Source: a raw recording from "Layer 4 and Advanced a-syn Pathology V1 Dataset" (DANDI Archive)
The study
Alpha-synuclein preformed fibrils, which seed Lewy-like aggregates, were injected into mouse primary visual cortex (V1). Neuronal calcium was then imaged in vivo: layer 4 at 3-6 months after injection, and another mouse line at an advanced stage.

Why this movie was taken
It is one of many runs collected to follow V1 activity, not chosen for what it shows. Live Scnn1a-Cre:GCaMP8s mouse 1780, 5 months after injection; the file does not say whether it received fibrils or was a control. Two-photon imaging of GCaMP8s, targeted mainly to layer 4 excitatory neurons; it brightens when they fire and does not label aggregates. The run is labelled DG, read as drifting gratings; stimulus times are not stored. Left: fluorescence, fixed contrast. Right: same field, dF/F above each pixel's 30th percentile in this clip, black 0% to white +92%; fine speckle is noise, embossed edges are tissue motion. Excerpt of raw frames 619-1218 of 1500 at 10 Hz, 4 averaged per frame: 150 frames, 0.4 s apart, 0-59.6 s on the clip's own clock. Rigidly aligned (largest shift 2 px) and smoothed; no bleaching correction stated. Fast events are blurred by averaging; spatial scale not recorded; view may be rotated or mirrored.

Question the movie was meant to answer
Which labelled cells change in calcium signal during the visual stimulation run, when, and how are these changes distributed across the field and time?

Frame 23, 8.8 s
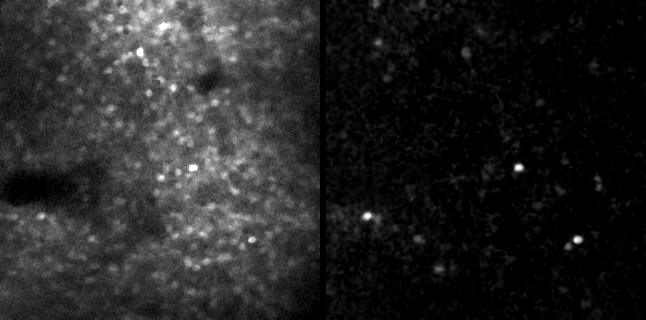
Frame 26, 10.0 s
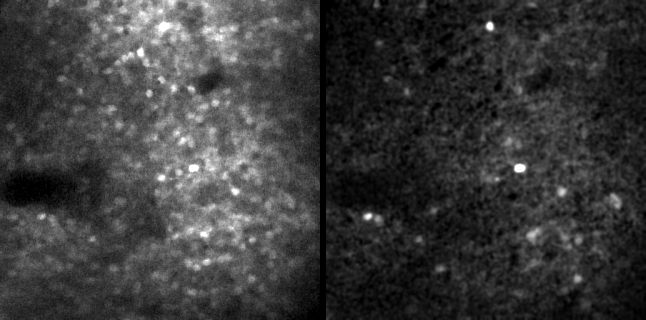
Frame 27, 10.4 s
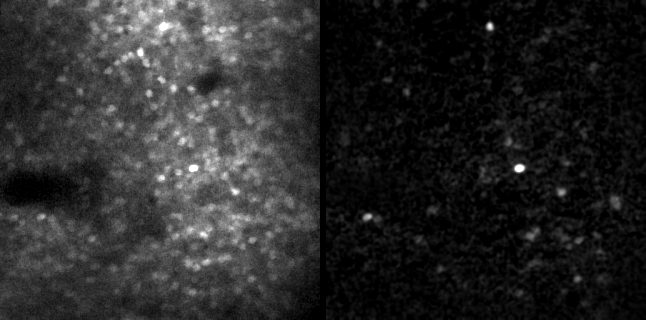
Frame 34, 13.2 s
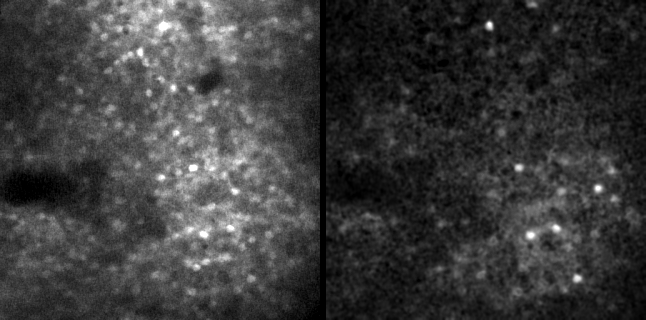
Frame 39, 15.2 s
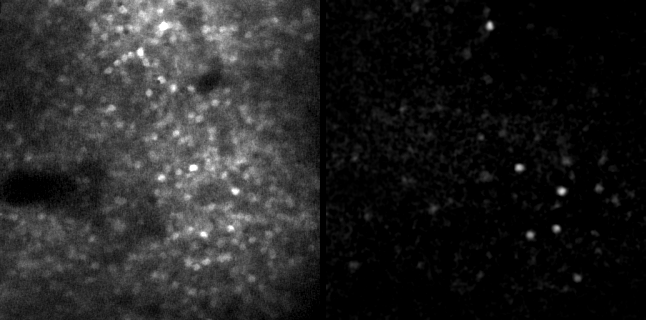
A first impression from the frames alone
Selected neurons fire roughly 1-2 s before the broad waves, as if each cycle has a selective phase and a shared phase. Seen: the central and lower-right neurons are strong at 8.4-8.8 s, before the 10.0 s wave. The upper-chain neuron and, weakly, what looks like the same lower-right neuron are active at 32.0 s, before the 33.6 s wave. The neuron left of the chain strengthens at 37.2-37.6 s, before 38.0 s, and upper cells brighten at 52.4 s, before the wave from 53.6 s. Inference: the cycle may contain two events, such as grating onset driving tuned cells and a later offset, screen change or feedback signal driving neuropil broadly. Early cells could also be spontaneous, and many other cells rise with the wave.

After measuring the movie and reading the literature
No separate early cells before the shared wave
In this mouse visual cortex clip a 4-second shared brightening is real, but in 0 of 6 movies did new cell activity pile up one to two seconds before the brightenings, and only 2 of the 5 named cells clearly switched on ahead of one.

What could not be tested comes first: no stimulus times are stored, only 60 of 150 s is available, and the named cells could not be followed into another run. The result applies to 437 automatic regions in one clip and, for the pre-wave test, six movies from four mice.

The first reader proposed that selected layer 4 neurons fire one to two seconds before broad waves. The bright cells and the waves are both there: the whole field oscillates at 4.0 s by about 6%. Neuropil phase, counted from recording start, agrees across the six movies (R=0.93) and four mice (R=0.96), although the rhythm is weak in four movies. A stimulus started with the recording is the likely, untested pacemaker.

The order is not supported. Of five named cells, two clearly start ahead of a cited wave: the lower-right one and the chain neuron, the latter by only 0.4-0.8 s before neuropil starts rising. The other three were already on when cited. The cell left of the chain is later rather than earlier in 4 of 4 active cycles. Across cells, 123 of 428 onsets fall 2.0-0.8 s before neuropil peaks, fewer than the 36.7% expected after shifting. Triggering on the late step of every cycle gives 177 of 428, or 41.4% against 39.3%. There is an excess in 0 of 6 movies, though the null ranges are wide.

Several results lean the other way. Of 52 cells active before the four cited waves, 28 were newly active, so carry-over explains less than half; four random windows would give about 51 new cells, however. Onsets form two bumps 1.2 s apart, stable across thresholds, but the split fails a second-harmonic test (p=0.26), and both bumps survive in 88% of cycle bootstraps. Neuropil shows the same two steps, and cells do not keep to one bump (p=0.77), although the method detects 30 cells forced early. Cell-specific 4 s phase does repeat between halves in six of six movies; in this clip 17 of 27 locked cells sit ahead of neuropil phase, only 2 by more than 0.8 s. Modest timing diversity is therefore likely.

Frame averaging cannot create a one-second lead. The thresholded dF/F display could: isolated persistent cells stand out in dark frames and are submerged in bright ones. Additive light leak is unlikely and lateral motion is small at 4 s; gain and focus changes are not fully excluded.

Reliable grating-driven neuropil beside variable cells is known in V1 (PMC5519560). Nothing new is established here.

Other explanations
(a) Two drive times per cycle, such as grating onset and offset, both moving cells and neuropil: about 17%. For: two bumps and two neuropil steps in main. Against: second harmonic p=0.26, 88% bootstrap, other timing elsewhere; no stimulus log to name either event.
(b) Reader's version, selective cells first and shared neuropil later: about 4%. Against: 0 of 6 movies with pre-wave excess; neuropil also rises at the early step; no stable membership by events.
(c) Spontaneous or arousal-linked activity alone: about 6%. For: many-second bouts, irregular waves. Against: sharp 4.0 s line, shared phase from recording start.
(d) Light, gain or focus artefact as the main cause: about 3%. Additive leak is unlikely (slope scales with local brightness, r=0.96); a multiplicative gain change would look the same. Lateral motion has little 4 s power (1.5% and 4%, r with neuropil -0.09 and -0.14). Mean-normalised sharpness falls as brightness rises (r=-0.90): expected when diffuse light rises, but focus change is not excluded by it. Discrete soma onsets after local correction argue for activity.

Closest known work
Nearest: PMC5519560 (opened in passages): two-photon mouse V1 layer 2/3, gratings evoke neuropil responses stronger and more reliable than variable nearby cells. Same: shared neuropil response beside variable cells. Differs: layer, indicator, 600 ms stimuli; no leading-cell test in the passages read. Left as new: nothing established; the untested remainder is stable cell-specific phase within a 4 s cycle in layer 4. PMC7092962 (opened in passages): about 90% of layer 4 cells respond to gratings; no soma-before-neuropil claim in passages read. PMC6971207 (opened in passages): Scnn1a-Cre layer 4, somatic and neuropil responses change oppositely with familiarity; phase-reversing gratings, about learning. PMC8643497 (opened in passages): fibril-seeded mice, somatosensory layer 2/3; no visual stimulation in passages read.

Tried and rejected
My first pre-wave test mixed early and late steps as triggers; rerun with fixed late step, fixed early step, neuropil peaks and the reader's four waves, same answer. My earlier wording that early cells are mostly carried over is withdrawn: 24 of 52. Also tried: second harmonic and cycle bootstrap, class membership with positive control, threshold and neuropil sweep, light leak, 12 s block structure (not evident in main), cell matching across runs (46 of 272 position matches, not the same cells by eye, so its null p=0.67 is uninformative). A check failed and was rerun. Processing: 4-frame averaging limits timing to 0.4 s and can blur leads under that but cannot make a 1-2 s lead; the display of dF/F above a per-clip 30th percentile, with dim pixels damped, favours bright persistent cells in quiet frames and hides cells under a bright wave, so it could create the impression of selective then shared phases; 60 of 150 s means 15 cycles; 8-bit clipping affects central, chain and upper-right cells. Automatic ROIs; central and top-cell ROIs poorly centred.

